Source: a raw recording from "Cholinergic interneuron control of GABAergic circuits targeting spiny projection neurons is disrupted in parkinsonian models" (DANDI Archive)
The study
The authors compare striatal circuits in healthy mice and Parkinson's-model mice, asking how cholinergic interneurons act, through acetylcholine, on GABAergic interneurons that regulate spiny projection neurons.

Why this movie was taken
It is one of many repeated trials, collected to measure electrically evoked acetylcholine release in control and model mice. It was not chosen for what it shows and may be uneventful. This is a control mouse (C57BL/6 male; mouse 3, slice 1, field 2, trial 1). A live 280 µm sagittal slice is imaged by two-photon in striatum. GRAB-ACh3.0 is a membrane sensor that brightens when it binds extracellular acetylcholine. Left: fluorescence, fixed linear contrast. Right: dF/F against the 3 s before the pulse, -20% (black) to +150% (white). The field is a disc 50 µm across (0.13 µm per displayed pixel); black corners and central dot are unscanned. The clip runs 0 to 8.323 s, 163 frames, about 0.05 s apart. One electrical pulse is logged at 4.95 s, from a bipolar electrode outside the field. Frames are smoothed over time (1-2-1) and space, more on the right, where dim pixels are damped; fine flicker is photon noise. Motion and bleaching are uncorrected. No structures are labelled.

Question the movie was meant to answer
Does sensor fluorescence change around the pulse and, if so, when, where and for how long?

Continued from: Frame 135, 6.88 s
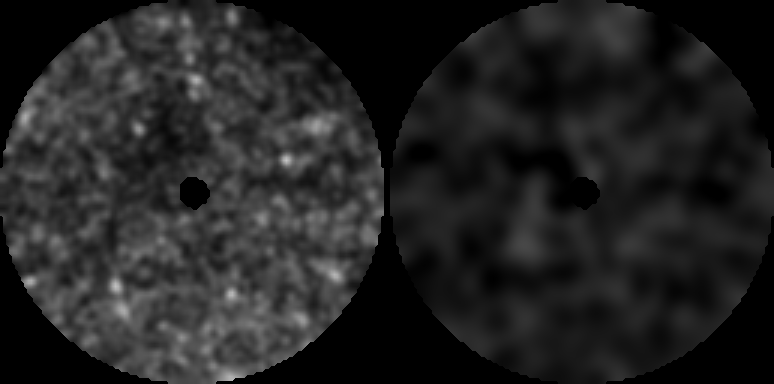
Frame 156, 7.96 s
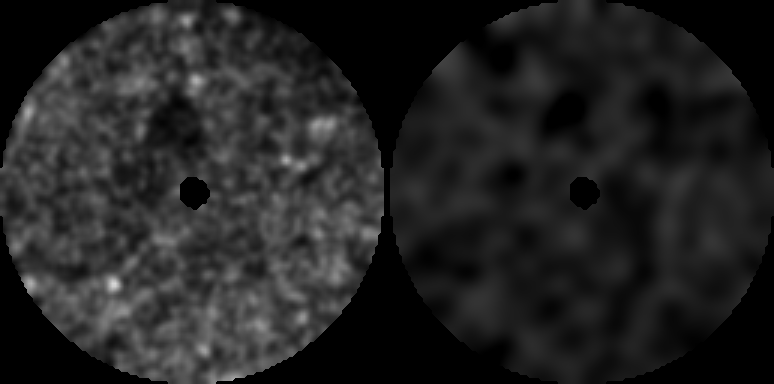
Acetylcholine remains at its resting level to 3 s after the pulse, with no delayed release or sustained undershoot that the sensor can resolve. The dark arc near the unscanned centre at 6.88 s is gone by 7.09 s, and the brighter dF/F patches beside the dim gap at 7.09 s and beside the centre at 7.40 s do not persist as slowly fading spots. Cholinergic axons may still fire in the background, but any such release is too small or too brief to separate from photon noise.

The dim gap is again compact and rounded at 7.96 s, after tapering to a narrow dark extension at 7.40 s. A section through an unlabelled cell body, perhaps with a process leaving it, would fit, but fibres remain possible. The dF/F dip inside the gap at 7.96 s matches its darker raw signal and is confined to it, so noise or slight focus movement is likelier than a local fall in acetylcholine.

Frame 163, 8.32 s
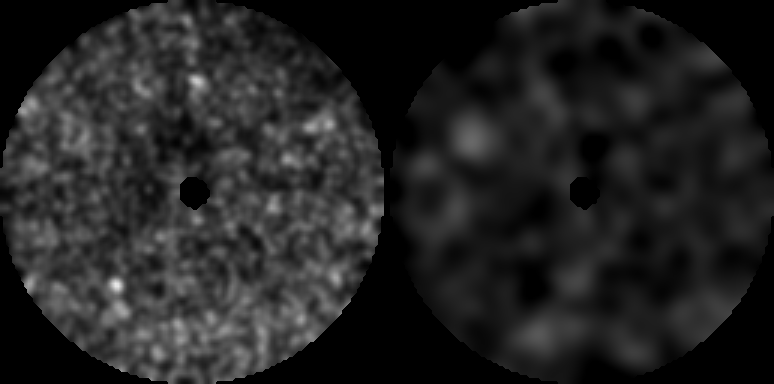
Acetylcholine stays at its resting level to the end of the recording, about 3.4 s after the pulse, with no delayed release that the sensor can resolve. A compact dF/F patch several micrometres wide, on the far side of the dim gap from the broken loop, stands out at 8.32 s at close to 50%, with slight raw brightening. It has no clear precursor at 8.27 s, and dark spots deepen elsewhere too, as expected if the last frame is noisier for lack of a following frame to smooth with. Spontaneous release just beginning there cannot be excluded, because no later frame shows whether it fades slowly.

A thin streak leads to the persistent punctum below the centre through much of 7.96 to 8.22 s, strengthening the idea of a fine process there.

Overall, this pulse evoked one widespread acetylcholine transient. Mean dF/F rose to about 66% within 0.1 s, fell to half in roughly another 0.15 s, had about a tenth left at 0.6 s, and was back at rest by 0.9 to 1 s, probably through brief axonal release, enzymatic clearance and sensor unbinding.

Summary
Cholinergic interneurons supply this neuropil with acetylcholine through dense axonal arbors. Acetylcholinesterase clears it, and GRAB-ACh3.0 on cell membranes reports what remains outside cells. Until about 4.8 s the tissue showed no transient, only small, shifting dF/F patches like photon noise and a slow field-wide decline, probably bleaching. dF/F rose weakly at 4.88 s, almost certainly because smoothing carried the response back before the pulse logged at 4.95 s. By 4.98 s acetylcholine was raised across almost the whole field, suggesting near-synchronous release from many overlapping axons, either excited directly or recruited by other inputs. Mean dF/F peaked near 66% at 5.03 s and fell at once, to half by about 5.18 s. It was about 20% at 5.29 s, about 4% at 5.55 s, and at its pre-pulse level by 5.8 to 6.0 s. Enzymatic clearance, with diffusion and sensor unbinding, probably set this fall. No resolvable second release or lasting undershoot followed, to 8.32 s.

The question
Yes, and for this trial the movie answers clearly whether and when, but only partly where. Sensor fluorescence rises around the pulse: 3.24 s shows rest, 4.88 to 4.98 s the rise, and 5.03 s the peak. It falls through 5.09 to 5.39 s, has about a tenth left at 5.55 s, and is at rest 0.9 to 1 s after the pulse. Smoothing leaves the onset uncertain by about a frame. The rise seems to start at the centre of the field, but the same centre-first order appears in another trial and another control mouse, so it comes from the scan order and not from acetylcholine spreading. Nearly the whole 50 µm field responds, somewhat more in the lower half than the upper (about 67 against 53%) and least in the broken loop. Another trial of this field gives a similar map, so part of the unevenness belongs to the tissue. Release sites and the extent beyond the field remain unresolved. One control trial cannot address the Parkinson's comparison.

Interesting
1. The sensor unloads quickly, with a decay time constant of about 0.23 s from 5.14 s onward; another trial of this field gave about 0.22 s. I am confident of the fall, but not of what limits it. In other striatal slices, inhibiting acetylcholinesterase prolonged this sensor's single-pulse signals without changing their peak (PMC13449880), so the enzyme probably matters. Fitting unsmoothed trials with and without an inhibitor here would separate clearance from sensor unbinding.

2. The broken loop is about 1.7 times brighter than its surroundings at rest, yet it gains only about 18% at 4.98 to 5.09 s, against about 60% elsewhere, and another trial repeats this. Neuropil just below it responds normally. I am confident the loop responds poorly, less so why: its signal may come from sensor inside a cell, other fluorescence, or sensor already occupied. The dim gap, by contrast, responds nearly in proportion to its low brightness, so it probably just contains little sensor. Saturating acetylcholine, a muscarinic antagonist and cell labelling would distinguish these explanations.

3. No broad, sustained undershoot follows the transient; fluorescence settles 2 to 3% below the baseline window, about where it had drifted just before the pulse. Any pause in cholinergic firing may be absent, too brief, or hidden because resting tone is low; I have low confidence in choosing among these. Averaged, bleach-corrected trials with cell-attached recordings, plus a muscarinic antagonist to define the sensor's floor, would test this.

